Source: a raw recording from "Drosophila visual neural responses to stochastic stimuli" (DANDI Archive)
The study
The authors change ion channel expression in single cell types of the fly's motion-detection circuit and ask how the timing of excitatory and inhibitory inputs relates to the speed tuning of motion detection. Mi1 neurons are excitatory medulla inputs to the direction-selective T4 cells.

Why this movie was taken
It is one of many recordings of visual responses in control and manipulated flies; this one is a control (Mi1_GC6f, female, no manipulation listed). Mi1 neurons in the optic lobe of a living fly express GCaMP6f, which brightens as calcium rises, imaged by two-photon (930 nm). One greyscale fluorescence panel; no structures are labelled, scale not recorded, and the picture may be rotated or mirrored. The excerpt covers raw frames 3621-4400 of 11576, 4 averaged per frame, 195 frames over 0-59.69 s (about 0.31 s each, assuming 13 Hz; the series header says 3 Hz). Fast changes are blurred by averaging. Smoothed by 1 px, fixed contrast, gamma 0.9. Frames appear already motion-corrected; 127 raw frames with large shifts were moved back, so black margins and jumps may appear. Stripes or uniform flicker are probably stray stimulus light. Stimulus content and times are not stored. The clip was not chosen for its content and may be uneventful.

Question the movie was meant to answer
How does calcium in control Mi1 neurons vary over time during a visual stimulus session?

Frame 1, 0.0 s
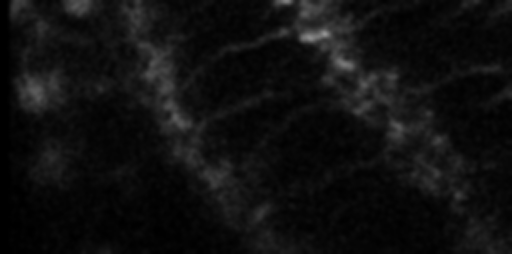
Mi1 neurons carry the ON (brightening) signal through the fly's medulla, and here their arbors form two roughly parallel bands, joined by thin neurites that cross the dark space between them. Each Mi1 occupies one retinotopic column and, from anatomical work, branches mainly in layers M1, M5 and M9/10. The bands are therefore probably two of these layers, although the unlabelled, possibly mirrored view does not say which. Neurites also continue beyond the second band, while the rounded, diffuse patches on the opposite side could be cell bodies or terminals of a third layer.

In other work, L1 releases glutamate that inhibits Mi1. Light lowers this release, so Mi1 depolarizes, calcium enters, and its cholinergic terminals excite T4 dendrites in M10. Mi1's response timing, set partly by its ion channels, therefore helps determine which speeds T4 prefers. This control recording shows how unmanipulated Mi1 calcium varies over time.

At this moment GCaMP6f signal is low and patchy: most arbors are dim, with a few brighter spots, mainly at one end of the second band. Those columns may hold more calcium, but a single frame cannot separate this from more indicator or better focus. Only changes over time can identify activity.

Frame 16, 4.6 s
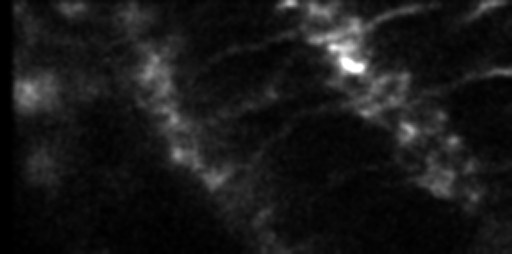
Calcium rises first in one small part of the second Mi1 band and then, about a second later and more weakly, across much of the population. Between 2.2 and 2.8 s a previously dim arbor brightens more than fourfold, up to the display limit, while the lattice-like arbor beside it barely changes. The neurite leaving the same area beyond the band brightens about threefold in the same 0.6 s, and a swelling on a thin branch between the bands brightens too. One or a few Mi1 cells have therefore probably depolarized, so calcium entered along their connected processes. The arbor stays bright to 4.6 s, longer than GCaMP6f decay alone would usually explain, so input probably persists.

From 3.4 s, patches along both bands and several neurites brighten too. Broad ON input could do this, as could a change in the fly's arousal; without stimulus times, neither can be confirmed. Tissue movement explains the early local rise poorly, because the lattice and neurites keep their positions and shapes, and the neighbouring bright process had already faded by 1.8 s.

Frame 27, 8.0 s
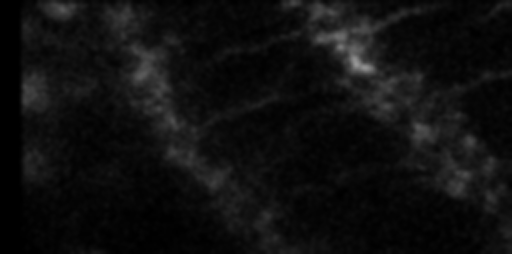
Calcium falls across the Mi1 population, but not in step. Both bands stay high until 5.5 s, then dim sharply by 5.8 s, the first band by about a third and the arbors farther along the second band by almost half. Meanwhile the early-responding arbor and its outgoing neurite stay bright, so its column probably still receives depolarizing input that its neighbours have lost. This weakens a single fly-wide arousal signal as the full explanation and fits inputs that differ between columns, as expected of a retinotopic array.

At 7.4 s patches along both bands partly recover, perhaps a second, weaker rise. Between 7.4 and 8.0 s the persistent arbor loses about half its displayed signal, and the outgoing neurite and the swelling between the bands fall with it. Connected processes dimming together suggest that depolarizing drive ended after about 5 s and that pumps cleared the calcium, which GCaMP6f can follow at this speed. The lattice blurs as the tissue shifts at 8.0 s, so focus may exaggerate the drop.

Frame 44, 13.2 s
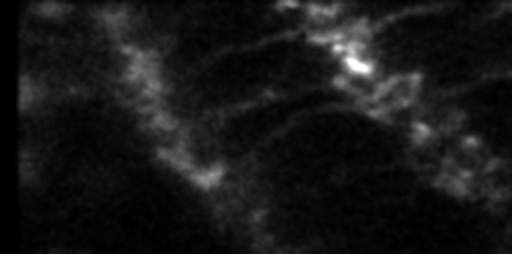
Mi1 calcium rises abruptly for a second time, about 10 s after the first rise, and most of the array joins in. Between 12.0 and 12.6 s the persistent arbor climbs back to the display limit. Its outgoing neurite and the swelling between the bands again brighten with it, so the same cell or cells probably depolarize once more. The first band, far cluster and lattice gain too from 12.6 s, with further gains to 13.2 s in the lattice and far cluster. A broad ON input could recruit many columns this quickly, although arousal remains possible.

Before that, the array is mostly dim. The persistent arbor rises partway between 8.9 and 10.5 s, never reaching its earlier level, then dims to 11.7 s while the first band brightens briefly at 11.4 s. Tissue shifts and blurring accompany these changes, so brain movement probably explains much of them. The second abrupt rise is harder to explain that way, because the arbor, neurite and swelling brighten together in a recognizable layout.

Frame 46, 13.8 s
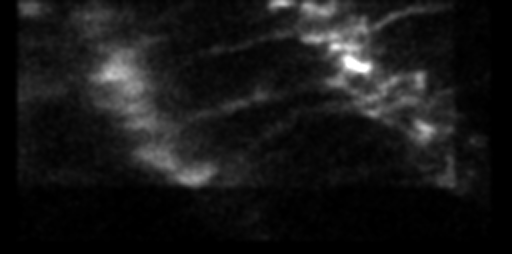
Mi1 calcium stays high as the broad rise continues, and the strongest gain moves to one end of the first band. There, a patch of arbor brightens between 13.2 and 13.5 s and stays bright at 13.8 s, while the arbor at the band's other end changes little. The neurite leaving the second band near the persistent arbor also brightens, and that arbor remains the brightest structure. Neighbouring columns thus seem to share a rise but differ in strength, probably because their ON inputs differ. If this raises transmitter release, those columns would excite their T4 partners more strongly.

The first band also shifts relative to the second and blurs by 13.8 s, so tissue deformation or a new focal plane may have brought different processes into view and could explain part of the local gain. The apparent loss of arbors at the far end of the second band comes from motion-correction margins, not falling calcium.

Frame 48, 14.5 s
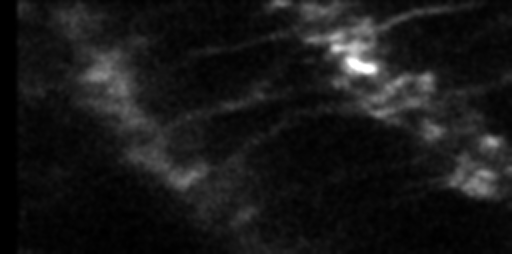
Calcium begins to fall in the first Mi1 band, while the second band largely holds its rise. The first band changes little at its upper end by 14.2 s, then dims along its length by 14.5 s, losing about a third of its peak signal, including in the end patch that had gained most. This comes about 2 s after the broad rise began. In other work, Mi1 calcium jumps at light onset and decays to a plateau within 2 s (PMC6845231), so the fall could be such adaptation as well as the end of the drive.

The persistent arbor remains the brightest structure, with its outgoing neurite still bright, although its signal is too near the display limit to show a small decline. The lattice also stays high, while the small arbor beyond it loses signal, mostly between 14.2 and 14.5 s, so nearby columns still differ. The far arbors returned as the correction margin cleared, which is not evidence of new activity. The bands also shifted, so refocusing may contribute to the first band's dimming.

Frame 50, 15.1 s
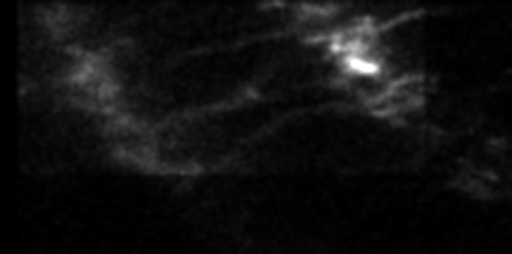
Mi1 calcium keeps falling in the first band, while the persistent arbor in the second band stays high. From 14.5 to 14.8 s the first band dims modestly along much of its length, yet the arbors at the far end of the second band largely hold their signal. Decay is therefore uneven across the array. Columns may adapt at different speeds or receive different input, or calcium may clear at different rates in different layers.

At 15.1 s the persistent arbor is undiminished, so continued depolarization remains the likeliest explanation, though display saturation could hide a small decline. The neurites crossing between the bands also remain visible.

The sudden loss of the far arbors, part of the lattice and the lower first band at 15.1 s follows straight correction margins, so it says nothing about calcium there. The first band also changes shape, so tissue movement probably contributes to its dimming.

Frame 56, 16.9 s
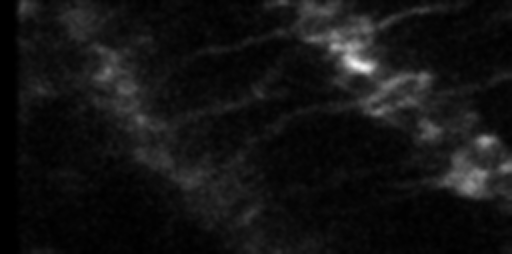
Mi1 calcium is settling across much of the array, while the persistent arbor stays high with only small fluctuations. Its bright core dims modestly and unevenly from 15.4 to 16.9 s, with a partial recovery at 16.3 s, and it remains by far the brightest structure. Its cell or cells therefore probably still receive depolarizing input more than 4 s after the second rise. The lattice-like arbor fades gradually over this interval, while the far cluster in the second band largely holds its signal. Such a slow loss, over more than a second, suggests adaptation or tapering drive more than abrupt closure of calcium channels, which would probably let GCaMP6f fall faster.

The first band dims by 16.0 s, recovers slightly at its upper end at 16.3 s, then fades again. That recovery coincides with a shift and sharper texture, so refocusing may explain it better than a new response.

The far arbors reappear at 15.4 s as the correction margin clears, not through calcium entry.

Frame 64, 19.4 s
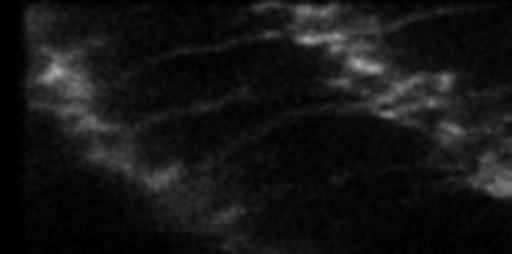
The strongly driven Mi1 cells lose their calcium signal again, about 10 s after their first fall, and brain movement then dominates. The persistent arbor is high at 17.2 s and has lost about half its displayed signal by 18.2 s, and its outgoing neurite dims with it. Both of its high periods have lasted about 5 s, with rises about 10 s apart and falls about 10 s apart. This regularity suggests an alternating stimulus, with ON input depolarizing the cells for about 5 s and calcium clearance following its end. Two cycles are little evidence, and stimulus times are not stored.

The arbor rebounds at 18.5-18.8 s and drops again by 19.4 s without regaining its full level. The first band brightens at 18.2 s, fades by 19.1 s, then nearly doubles within 0.3 s at 19.4 s as the bands move apart. Movement has probably brought other processes into focus, and these swings are weak evidence of changing input. The far cluster's loss at 18.8 s follows a correction margin.

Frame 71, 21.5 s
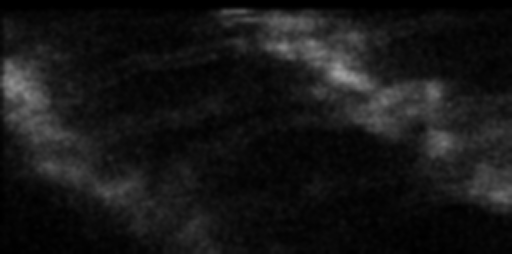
Brain movement dominates while the strongly driven Mi1 cells stay in a low period. The persistent arbor flickers at 19.7 and 20.3 s, then settles well below its earlier high level by 20.9 s, as expected if its depolarizing input is absent. Its brief flickers come while the bands are moving apart and the tissue is most deformed, so a change of plane explains them better than new calcium entry.

The first band loses much of its signal between 19.4 and 19.7 s, stays dim to 20.6 s, then climbs from 20.9 to 21.5 s, mainly at its upper end. Renewed ON input could depolarize those columns on this timescale, and the gain continues even as fine texture blurs, which by itself should lower peaks. The crossing neurites fade as the first band gains, however. A rise shared along each Mi1 cell should not dim them, so defocus is likelier, although calcium could rise locally in the arbors. The abrupt fall after 19.4 s suggests that the earlier brightening was mostly a brief change of plane.

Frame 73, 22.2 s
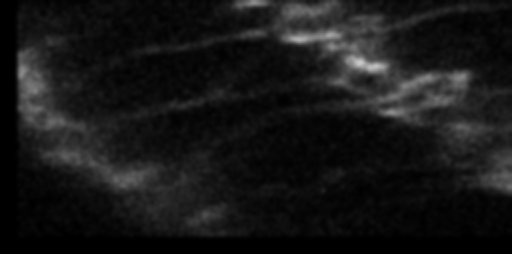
Most of this change is probably the brain returning to an earlier plane, with at most a modest Mi1 calcium rise at the end. By 21.8 s the lattice-like arbor resolves from a diffuse patch into separate strands, and the neurites crossing between the bands reappear. These thin shafts, which link each Mi1 cell's layers, had therefore moved out of focus rather than lost calcium.

The first band dims as this plane returns, so its apparent rise to 21.5 s is weaker evidence of renewed ON input than I suggested.

From 21.8 to 22.2 s, with the layout nearly unchanged, the first band partly recovers and the persistent arbor, lattice and crossing neurites all brighten. A rise shared along the cells would look like this, and broad ON input could produce it. However, their outlines also sharpen and the small arbor beyond the lattice fades, so better focus could explain much of the gain.

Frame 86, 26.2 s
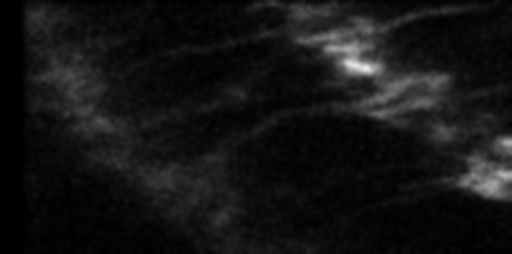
The strongly driven Mi1 cells enter a third high period, about 10 s after the second, and several other columns brighten briefly within it. The persistent arbor climbs from 22.2 to 23.1 s and stays high through 25.8 s. The process beside it keeps its signal, so a change of plane has not simply replaced one with the other. A third rise at the same spacing makes a regularly alternating ON stimulus likely, though stimulus times are not stored. The lattice and first band dim to 23.7 s, but the bands lie far apart and the first band partly leaves the field, so movement probably contributes.

Between 24.3 and 24.9 s the lattice, the small arbor beyond it, the far cluster and the upper first band all gain signal. The drive may recruit these columns later, although the lattice also sharpens and the far cluster re-enters the field.

By 26.2 s the first band is dim again and the persistent arbor has dimmed slightly, while the far cluster stays bright. An additional bright patch beside the cluster appears as tissue shifts into view, and is not clear evidence of new activity.

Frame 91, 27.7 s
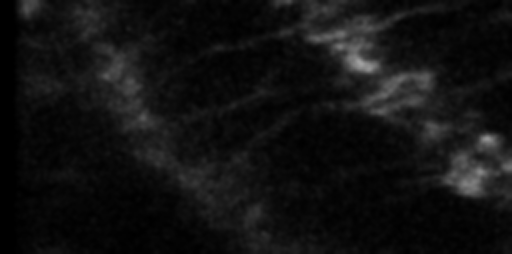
The strongly driven Mi1 cells lose calcium a third time, again about 10 s after the previous fall. The persistent arbor is bright through 27.4 s, then loses about 40% of its displayed signal within about 0.3 s. Its outgoing neurite and the swelling between the bands dim in the same step. The neighbouring lattice keeps its strands and dims only slightly, so loss of ON input followed by calcium clearance explains the drop better than a change of plane. The high period has again lasted about 5 s, which strengthens the case for an alternating stimulus.

Elsewhere the Mi1 cells show no clear shared response. The first band slides steadily back toward the second from 26.5 to 27.7 s and changes texture, while its signal stays low. The medulla layers therefore seem to be recovering from their deformation, probably as the fly moves.

The far cluster remains bright and separates into distinct arbors as tissue shifts into view. Its calcium may still be elevated, but steady brightness could equally reflect more indicator there.

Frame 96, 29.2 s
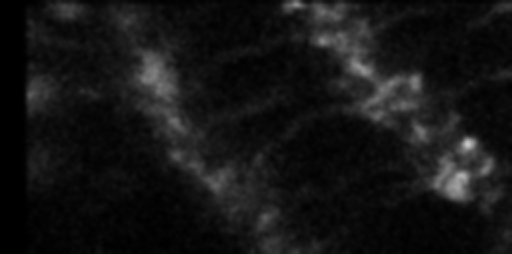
Mi1 calcium probably rises across several columns after 28.6 s, while the strongly driven cells remain in a low period. Before that, the far cluster dims from 28.0 to 28.6 s and the first band stays low, as tissue movement brings partly different arbors into view. Then, within about 0.3 s, the first band, the far cluster and the small arbor beyond the lattice all brighten, while the lattice gains less. Something has probably depolarized these columns together and opened their calcium channels.

Sharper focus at 28.9 s probably adds to this jump. Yet by 29.2 s the cluster is brighter still, although its separate strands are merging, which focus loss alone would not readily produce. The upper first band also holds its gain.

The persistent arbor does not share the rise, so its alternating drive is probably not the cause. Local ON input to other columns or a change in arousal could raise calcium there, but a change of plane could also contribute.

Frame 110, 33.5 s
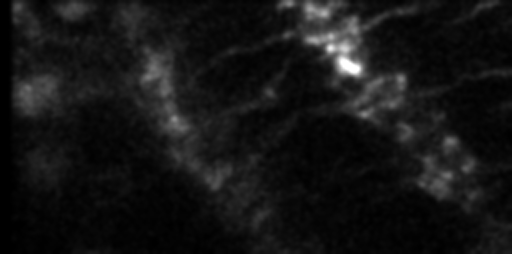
Mi1 calcium follows two courses here: the shared rise fades, then the strongly driven cells respond for a fourth time, again about 10 s after their last rise. From 29.2 to 30.8 s the first band, lattice and far cluster all dim although the lattice keeps its strands, so waning drive and calcium clearance probably contribute. The first band and crossing neurites partly recover by 31.4 s, perhaps a weak new response.

Between 32.0 and 32.9 s the persistent arbor brightens about threefold to the display limit. The arbors just beside it, its outgoing neurite and a thin branch with a swelling between the bands all gain about threefold in the same frames, while the lattice and far cluster hardly change. Calcium entering along one or a few depolarized cells explains this well. The branch and swelling have probably been revealed by calcium, because the surrounding processes keep their layout as they appear.

The regular spacing makes an alternating ON stimulus much likelier than chance movement. The arbor stays bright at 33.5 s, when the lattice recovers slightly.

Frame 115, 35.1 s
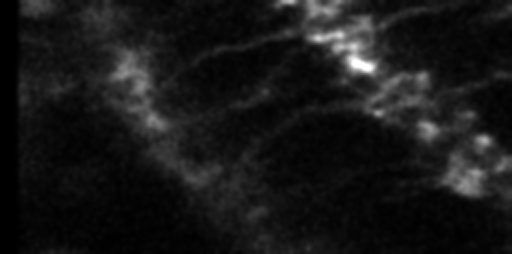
Mi1 calcium probably rises modestly in some columns of the second band, while the persistent arbor keeps its high signal. The first band and far cluster dim slightly to 34.2 s, then both brighten by 34.5 s. After a small dip the far cluster is brightest at 35.1 s, and the small arbor beyond the lattice also ends brighter than it began. The lattice between them and the persistent arbor changes little, so focus alone is a less complete explanation, and ON input may be recruiting these columns unevenly.

Brain movement still limits this reading. The two bands move apart, and the crossing neurites become easier to trace from 34.8 s, so partly different processes are probably in plane. The swelling on the thin branch fades while the persistent arbor stays near the display limit. Its calcium may be adapting, which saturation would hide in the arbor, or it may be tilting out of plane. The rounded patch beyond the first band disappears as tissue shifts out of the field, not through calcium loss.

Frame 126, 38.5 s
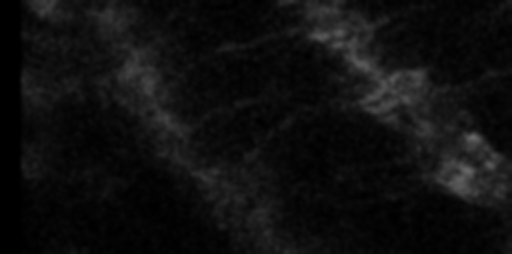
The strongly driven Mi1 cells lose their signal again, on schedule about 10 s after the previous fall, just as the rest of the array shows its broadest and brightest rise so far. At 37.5 s the lattice brightens by about a third, the far cluster by a fifth, and the upper first band more than doubles within 0.3 s. Their layout barely changes and the dark tissue between them stays dark, so neither stray light nor focus explains this readily. The gain is brief: by 38.2 s most of it is gone. It may reflect local ON input, arousal or a response to the stimulus change itself.

The persistent arbor does not share the rise. It falls to about half between 37.2 and 37.8 s and to under a third by 38.5 s, with its outgoing neurite and the swelling. Loss of ON input after another 5 s high period, followed by calcium clearance, explains this well. The lattice and far cluster keep their strands as it fades.

By 38.5 s both bands and the neurites are dim and the lattice's strands rearrange, so movement probably adds to the final loss.

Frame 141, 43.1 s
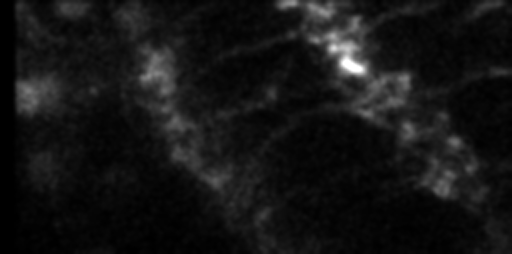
The strongly driven Mi1 cells respond for a fifth time, 10 s after the last rise, because calcium probably enters them again at the next ON phase. From 39.4 to 42.5 s the persistent arbor's place holds only dim strands and its neurites are faint. Between 42.5 and 42.8 s the arbor brightens almost fourfold, and by 43.1 s it is at the display limit. The swelling between the bands brightens threefold at the first step, and the outgoing neurite follows by 43.1 s. The lattice, the far cluster and the streak-like process beside the arbor keep their positions and remain visible. A shift of the imaging plane is therefore an unlikely cause, and depolarization of one or a few cells fits better.

Elsewhere, the first band brightens to 39.7 s and dims by 40.6 s, along with the lattice and far cluster, so a brief shared response is possible in the low period. The lattice also gains at 42.5 s, just before the arbor does, but its strands sharpen, so focus may explain that part.

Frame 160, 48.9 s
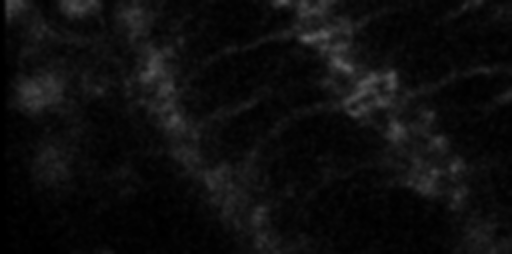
The strongly driven Mi1 cells end another high period of about 5 s, again 10 s after the previous fall. The persistent arbor stays bright to 47.4 s, loses more than a third of its displayed signal by 47.7 s, and is down to about a quarter by 48.9 s. The swelling and the outgoing neurite fade with it. The lattice and neighbouring processes stay in place throughout, so loss of ON input followed by calcium clearance explains the fall better than a change of plane.

As the arbor falls, the rest of the array rises briefly. At 48.0 s the lattice, far cluster and upper first band gain signal, much as they did at 37.5 s when the previous fall began. These columns may receive separate input, or may react to the stimulus change. By 48.9 s they are dimmer than at 47.1 s although the lattice keeps its strands, so shared loss of drive and calcium clearance probably explain this fall too.

Earlier, at 44.3 s, the lattice and its crossing neurite brighten together. Calcium rising along one cell could do this, but sharper strands make focus an alternative.

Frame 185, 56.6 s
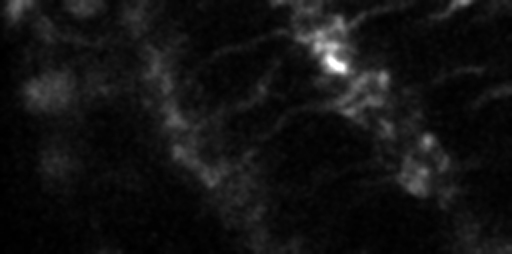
Mi1 calcium rises in two separate steps: first across many columns, then in the strongly driven cells at their regular time. After a low at 49.8 s, the lattice, first band and far cluster brighten between 51.1 and 52.0 s, the lattice and first band almost doubling. The layout changes little, although sharper strands suggest that focus adds something. The persistent arbor stays dim, so this shared rise comes before its next drive. Arousal or other visual input could cause it.

Between 52.3 and 52.9 s the first band dims while the persistent arbor brightens more than threefold, with the swelling and its outgoing neurite, 10 s after the last rise. The lattice keeps its place and strands, so calcium entry at a new ON phase explains this better than a plane shift. The arbor then stays near the display limit to 56.6 s. Because it is dim in every low period, its brightness cannot come from high indicator content alone.

At 55.4 s the lattice fades as the far cluster brightens, then partly recovers. Their columns may receive different input, but the cluster's changed layout makes tilt an alternative.

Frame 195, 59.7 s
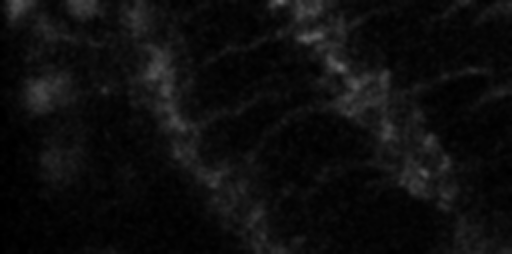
The strongly driven Mi1 cells lose their signal for the sixth time, 10 s after the previous fall, completing the last cycle of the clip. The persistent arbor is still near the display limit at 57.2 s, has lost almost half its displayed signal by 58.2 s, and is faint by 59.1 s. The swelling and its outgoing neurite dim over the same 2 s. The surrounding processes stay in place, so loss of ON input followed by calcium clearance explains this better than slow depth drift.

The other columns show no clear new response. The lattice and far cluster dip by 57.8 s and partly recover at 58.2 s without exceeding their level at 57.2 s. Blurring at 57.8 s probably exaggerates the dip. They then fade by 59.1 s and stay low, while the first band dims less, so columns or layers again differ.

The recording ends with the array at generally low signal, in the phase when the driven cells are inactive. Six rises and six falls at a regular 10 s interval make a stimulus-locked response very likely, although the stored data do not give the stimulus times.

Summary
Mi1 neurons carry brightening signals through medulla columns to T4 cells. Known from other work, light relieves L1's glutamatergic inhibition, so Mi1 depolarizes, calcium enters and transmitter is released. Here their arbors form two bands, probably medulla layers, joined by thin neurites.

One small group of Mi1 processes switches between high and low calcium with a regular 10 s period, about 5 s in each state. It rises near 2.5, 12.3, 22.5, 32.5, 42.8 and 52.6 s and falls near 7.7, 17.7, 27.7, 37.6, 47.7 and 57.6 s. Its arbor, outgoing neurite and a swelling between the bands brighten together in the clearest cycles, so one or a few whole cells are probably active. The lattice, far cluster and first band follow the same cycle weakly, averaging 15-40% brighter in the high periods, but also show brief rises of their own.

Brain movement is strong from about 8 to 27 s, when the bands separate and the tissue deforms. Movement cannot explain the cycle, because most of the later rises and falls occur while surrounding processes keep their positions and shapes.

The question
The movie answers this well for one group of cells. Control Mi1 calcium alternates every 5 s, rising over about 0.6 s and falling over about 1-2 s. In other work, alternating 5 s ON and OFF full-field flashes make Mi1 calcium rise at ON and then settle to a plateau (PMC6845231). Another control fly in this dataset cycles at the same 10 s period, which supports a shared stimulus; a second excerpt from this fly does not, so its stimulus may have differed. The high periods are therefore probably the ON phases.

Limits remain. Stimulus times are not stored, the seconds assume 13 Hz imaging, and display saturation hides any decay from peak to plateau in the brightest arbor. Neither speed tuning nor true response delay can be measured.

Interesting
1. Why do neighbouring columns follow the cycle so unequally? The persistent arbor is about two to three times brighter in its high periods, the lattice only about 1.4 times. The screen may cover only some columns' receptive fields, or the cell may hold more indicator or respond abnormally. The difference is certain, the cause is not. Mapping each column's receptive field, with a calcium-insensitive red marker in the same cells, would separate these.

2. Brief broad rises at 37.5 and 48.0 s come as the driven cells begin to fall, and another at 51.4-52.0 s comes just before they rise. Those columns may receive other visual input or a change in arousal. Confidence is low, since not every transition shows one. Recording stimulus times and behaviour, then repeating in darkness, would test it.

3. The medulla seems to deform, not just slide: the bands separate and the crossing neurites straighten at 22.2 s, then curve again by 35.1 s. Muscles that move the fly's retina are one candidate (they also shift receptive fields, PMC10103069), but the source is a guess. Fast volumetric imaging of a structural marker with body video, before and after immobilizing the muscles, would test it.

